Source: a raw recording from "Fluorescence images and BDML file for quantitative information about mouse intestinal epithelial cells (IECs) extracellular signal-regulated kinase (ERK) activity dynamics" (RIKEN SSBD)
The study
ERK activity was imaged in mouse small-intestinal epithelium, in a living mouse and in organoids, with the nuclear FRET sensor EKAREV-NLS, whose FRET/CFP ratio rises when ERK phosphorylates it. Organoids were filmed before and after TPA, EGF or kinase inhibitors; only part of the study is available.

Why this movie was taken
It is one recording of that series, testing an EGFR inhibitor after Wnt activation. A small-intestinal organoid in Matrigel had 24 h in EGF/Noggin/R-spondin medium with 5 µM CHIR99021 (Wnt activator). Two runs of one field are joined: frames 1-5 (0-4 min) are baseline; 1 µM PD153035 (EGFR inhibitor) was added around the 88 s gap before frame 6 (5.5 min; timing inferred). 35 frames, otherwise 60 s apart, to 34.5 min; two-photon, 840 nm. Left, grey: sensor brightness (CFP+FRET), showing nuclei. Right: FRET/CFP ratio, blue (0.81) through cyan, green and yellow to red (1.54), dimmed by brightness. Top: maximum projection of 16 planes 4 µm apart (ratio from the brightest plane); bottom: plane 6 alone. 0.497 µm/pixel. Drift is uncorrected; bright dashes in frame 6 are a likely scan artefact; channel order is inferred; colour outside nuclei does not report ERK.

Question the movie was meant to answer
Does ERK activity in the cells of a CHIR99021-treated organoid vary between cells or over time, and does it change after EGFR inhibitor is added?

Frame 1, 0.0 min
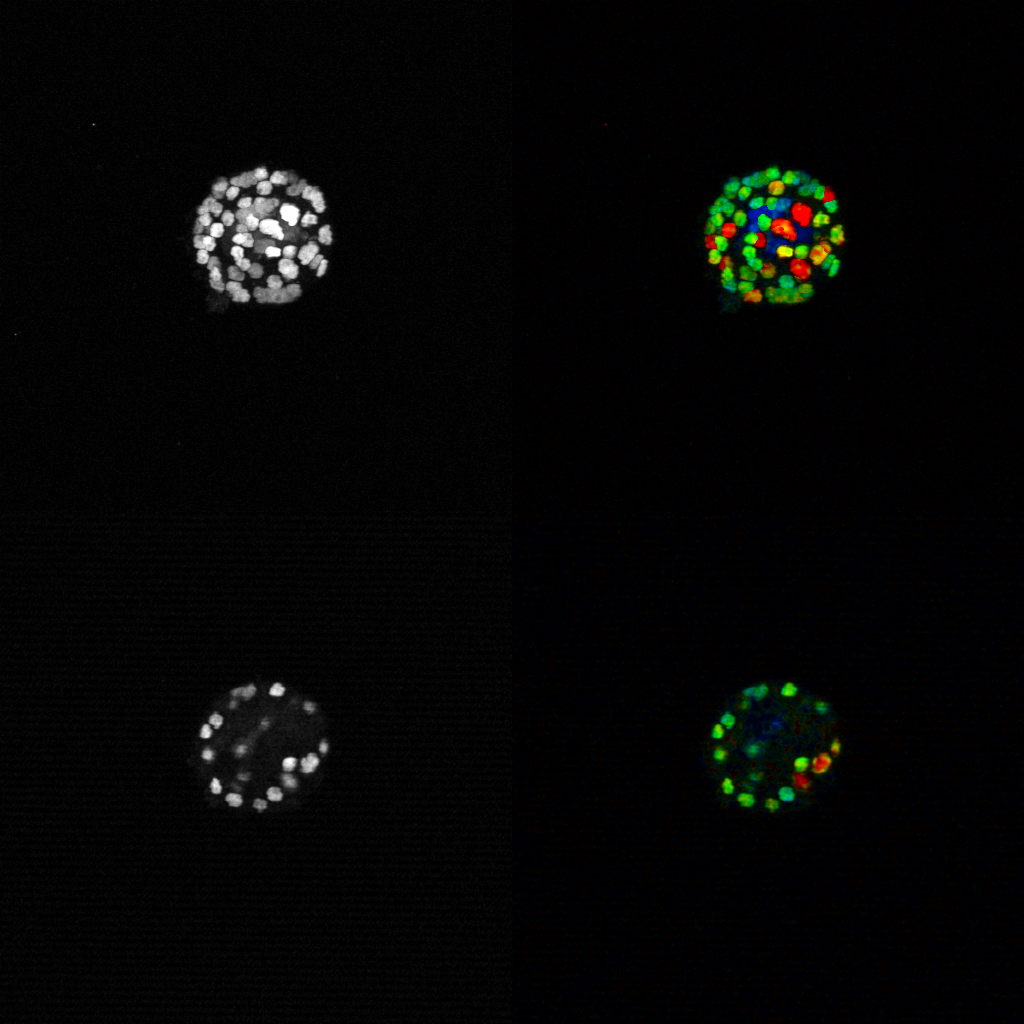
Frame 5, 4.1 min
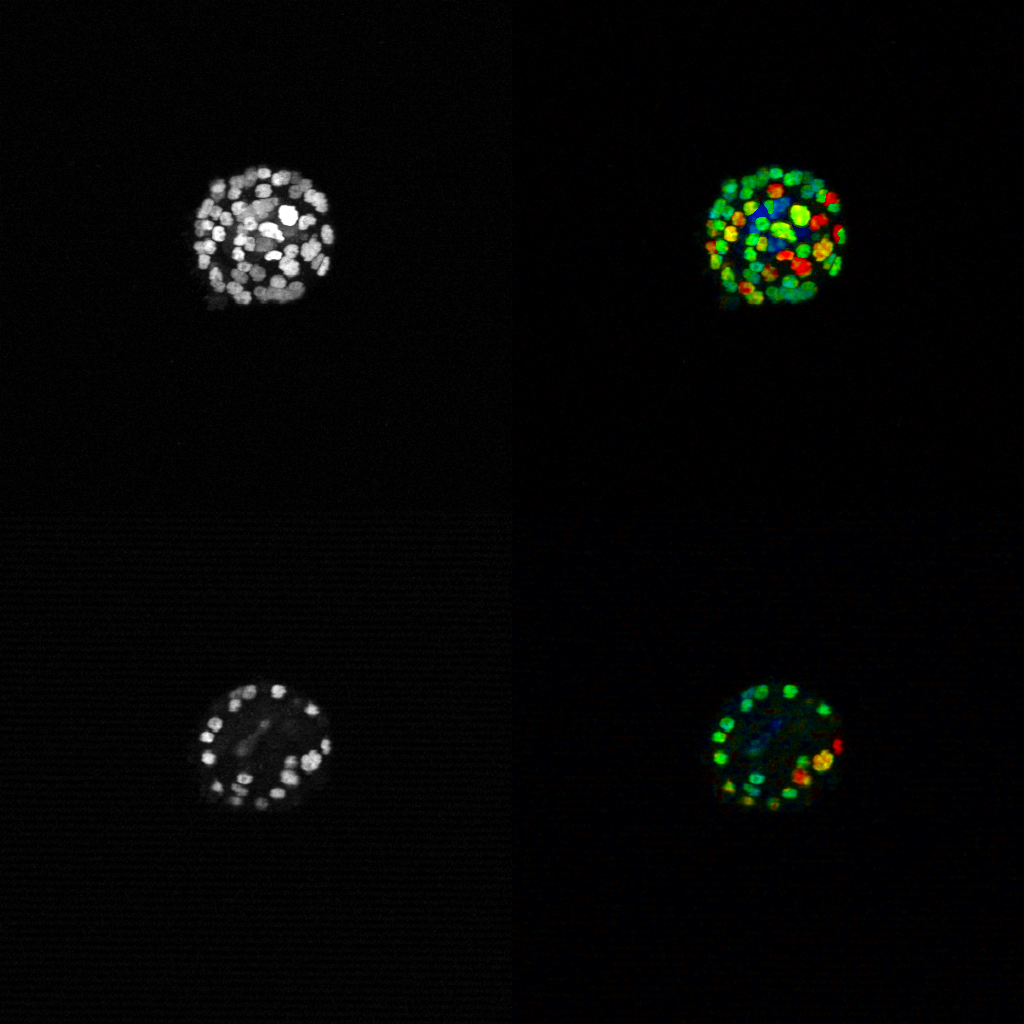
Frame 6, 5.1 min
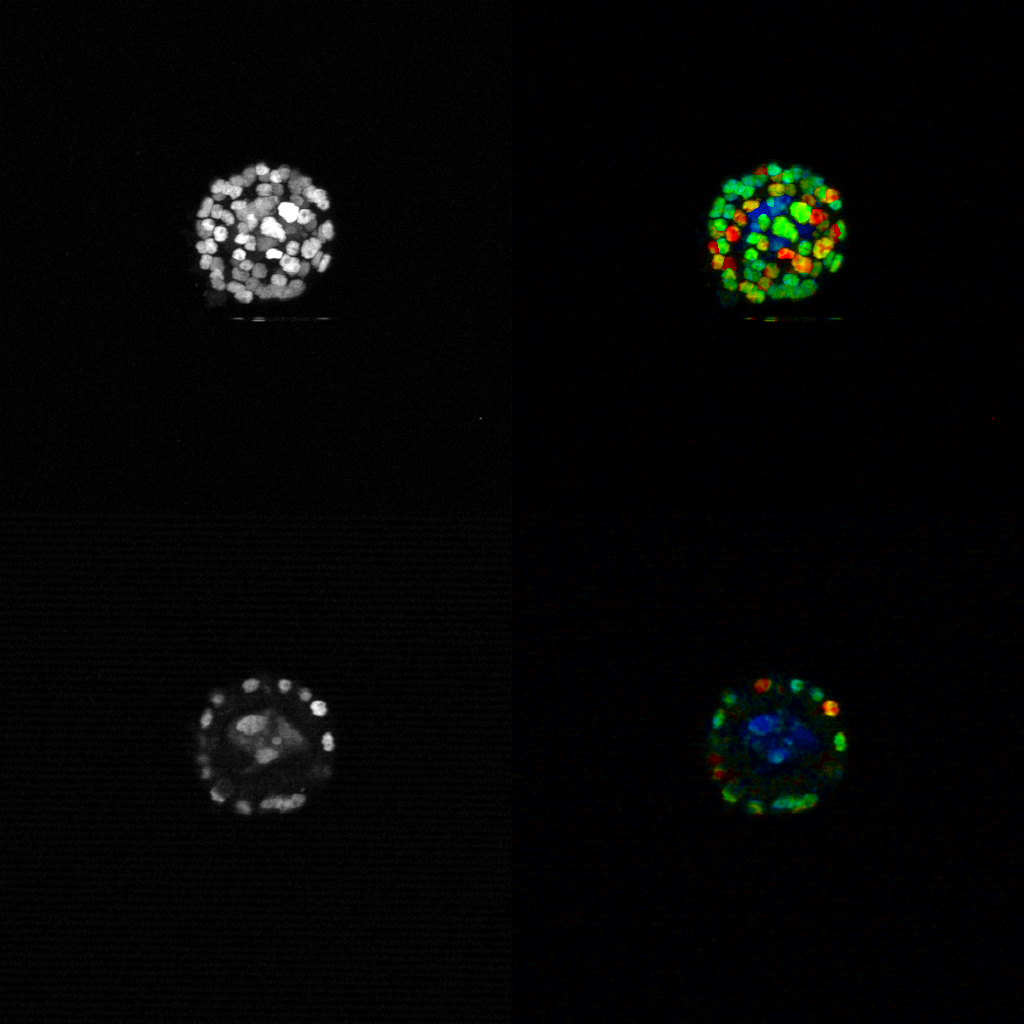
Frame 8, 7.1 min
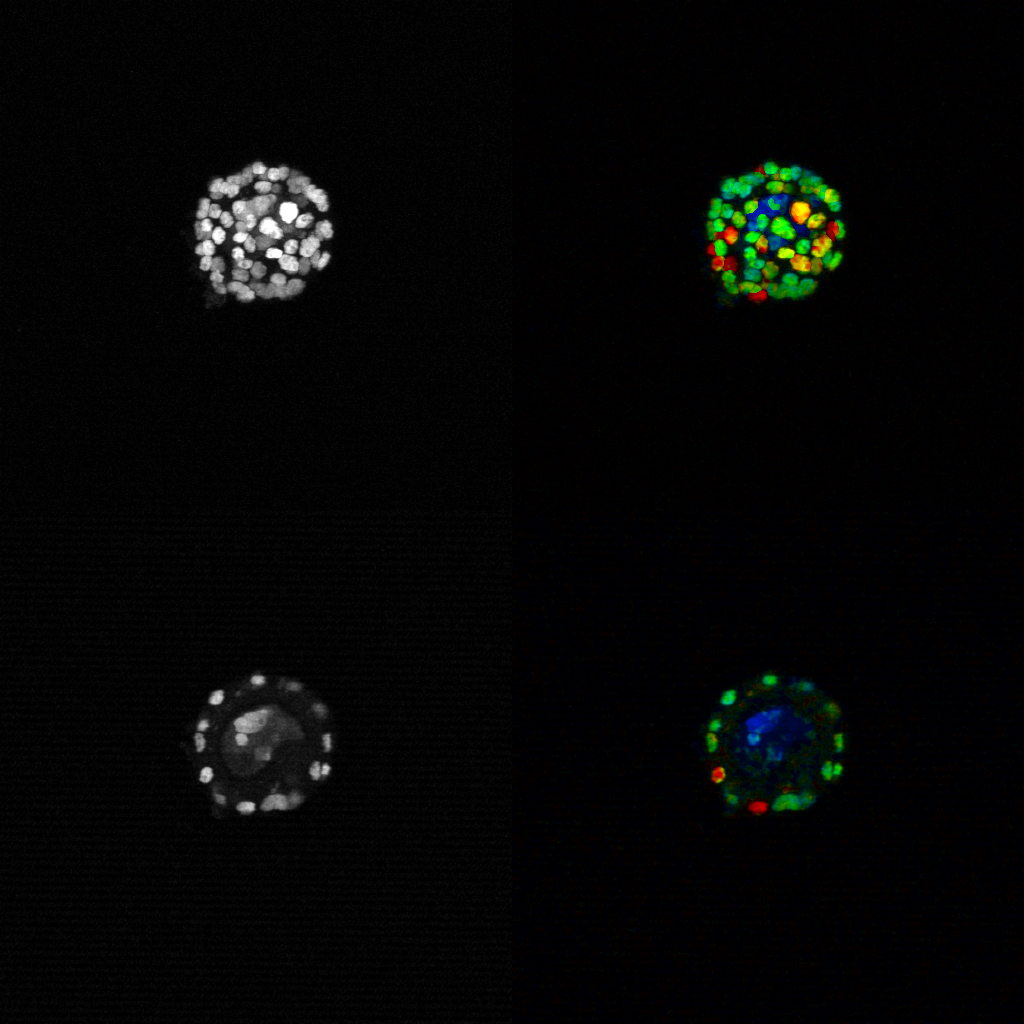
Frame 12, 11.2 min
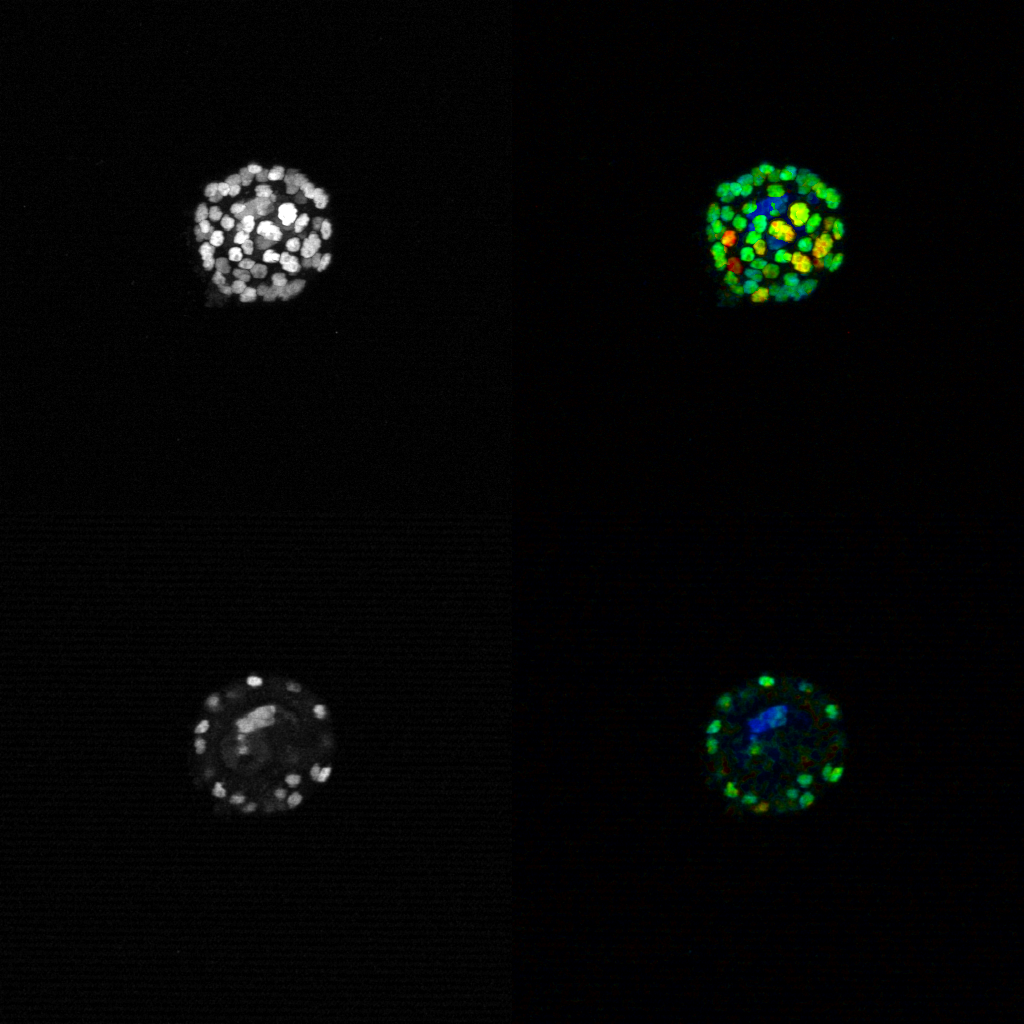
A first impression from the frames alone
One neighbouring pair keeps moderately high ERK-sensor phosphorylation despite EGFR inhibitor. Seen: both cells are high at 0 min. The inner one falls from the top of the scale to about 1.3 by 12-14 min, the outer one falls little, and both then stay near 1.3-1.4 to the end while almost every other cell is intermediate (median about 1.13). Neither divides. Inference: an EGFR-dependent part may sit on an EGFR-independent part, and adjacency suggests shared lineage or a local ligand niche (for example MET, FGFR, or ERBB2/3 input, or a differentiated cell type with its own ERK drive). CDK1 phosphorylation of the sensor is a known alternative, weakened by more than 30 min without mitosis.

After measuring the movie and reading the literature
Two neighbouring cells stay high despite EGFR inhibitor
After an EGFR blocker was added to one mouse gut organoid, the flickering ERK-sensor signal died away in the other cells that could be followed, but two neighbouring cells with large-looking nuclei kept a steady, moderately high signal to the end; the movie cannot show whether ERK itself or a cell-cycle kinase is behind it.

The tests that would name the cause (MEK, CDK1 or ErbB2 inhibitor, a CDK1-insensitive sensor, phospho-ERK or cell-cycle staining) cannot be run here, and there is no vehicle-only run. What follows is one pair in one organoid.

The organoid begins with many nuclei flashing high on the ERK sensor. After PD153035 the pulses die away over about ten minutes and the tissue settles near a ratio of 1.13. Two neighbouring nuclei do not settle. The edge cell reads 1.42 at baseline, dips to 1.31 and holds at 1.38. The cell just inside it falls from at least 1.52 to 1.29, then creeps to 1.36. In frames 21-35, 2 of 33 cleanly followed nuclei average above 1.25, and both are this pair; none of 553 measurements of other nuclei exceeds 1.27. Plane 6 alone gives the same values at baseline and late, so the projection did not produce the contrast, although the middle of the recording rests on the projection. The nuclei are adjacent, 12-13 um between centres, usually with a thin gap.

The inferred two-layer signal in the inner cell is not needed: its fall may be a pulse ending, as pulses also ended before the drug. Adjacency is weak evidence, since 8-9% of nucleus pairs lie as close, and the two do not detectably fluctuate together.

Two causes fit about equally. One is real ERK activity that does not need EGFR: the matching paper, PMC5988836, reports ErbB2-driven sustained activity and a further fall when ErbB2 inhibitor is added to EGFR inhibitor after CHIR. The other is CDK1 acting on the sensor in G2 (PMC7615346). Both nuclei are large in projection, and 2 of 6 large against 0 of 27 smaller nuclei are high. Against CDK1, 4 of 6 large nuclei are ordinary, the inner nucleus is not large in plane 6, a looser segmentation showed no size effect, the edge cell does not ramp, and neither divides. Missing division is weak evidence, because G2 usually lasts longer than the movie (established knowledge).

No other movie opened has EGFR inhibitor or CHIR, so repetition is untested. In ENR_EGF, 8 of 158 nuclei passed the steady-high threshold, but only one is unambiguous and about three more plausible.

The observation stands as a two-cell description; its cause is open.

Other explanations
1. Distinct cell type or lineage with its own ERK drive (inside B). For: PMC6606648 reports cell-type-dependent ERK in mouse intestinal organoids, mainly with oncogenic KRAS. Against: no marker here.
2. Local ligand niche or relay (inside B, small). For: the inner cell's neighbour rises from about 1.15 to 1.27 in the last two frames. Against: the nucleus between the pair stays at 1.10-1.20, and the two do not fluctuate together.
3. Projection, colour or optical offset, about 10%. Against: the same values in plane 6 alone at both ends, unremarkable brightness, ordinary neighbours. Not excluded: a fixed cell-specific CFP/FRET offset in the outer cell, which changes little; the inner cell did change.
4. Chance adjacency: 8-9% of nucleus pairs are as close, so one adjacent pair is weak evidence for kinship or niche.
5. Two-part inner signal: possible, but its fall coincides with the run change and may be a pulse ending; the two central nuclei fell during baseline without drug.

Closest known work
Nearest: PMC5988836 (passages read; apparent source). Same sensor, CHIR treatment and inhibitor; reports residual basal activity lowered further by ErbB2 inhibitor. What is left as new: that in this one organoid 2 of 33 followed nuclei, adjacent, stood clearly above the rest late in the run.
PMC7615346 (passages read): ERK reporters respond to CDK1, with late-G2 rise in colorectal cancer cells (it cites another study for this). Differs: zebrafish and Drosophila, no EGFR inhibitor.
PMC6606648 (passages read): cell-type-dependent ERK in mouse intestinal organoids, including with CHIR. Differs: mostly KRAS-driven, no comparable live dynamics.
PMC10257726 (passages read): EKAREV-NLS in mouse ES cells; pulsing and non-pulsing cells, pulses and baseline MEK-dependent. Differs: cell type and drug.
PMC12706509 and PMC3926607 (passages read): sensor papers, nothing on such cells.

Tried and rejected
Display, depth and brightness artefacts: unlikely from single-plane readings. Size as predictor: conflicting (none; rho 0.40 in the cleaner set of), so not used to decide. Shared fluctuations of the pair: none detected. Automatic trace of the outer cell before frame 20: mis-tracked. Large-area list in a check: many merged masks, replaced by a check. The figure of 8 of 158 steady-high nuclei in ENR_EGF: reduced after inspection. Searches for CDK1/EKAREV, sister correlation and EGFRi escape gave no closer case; the primary colorectal organoid study behind the CDK1 statement was not found in the searchable set.

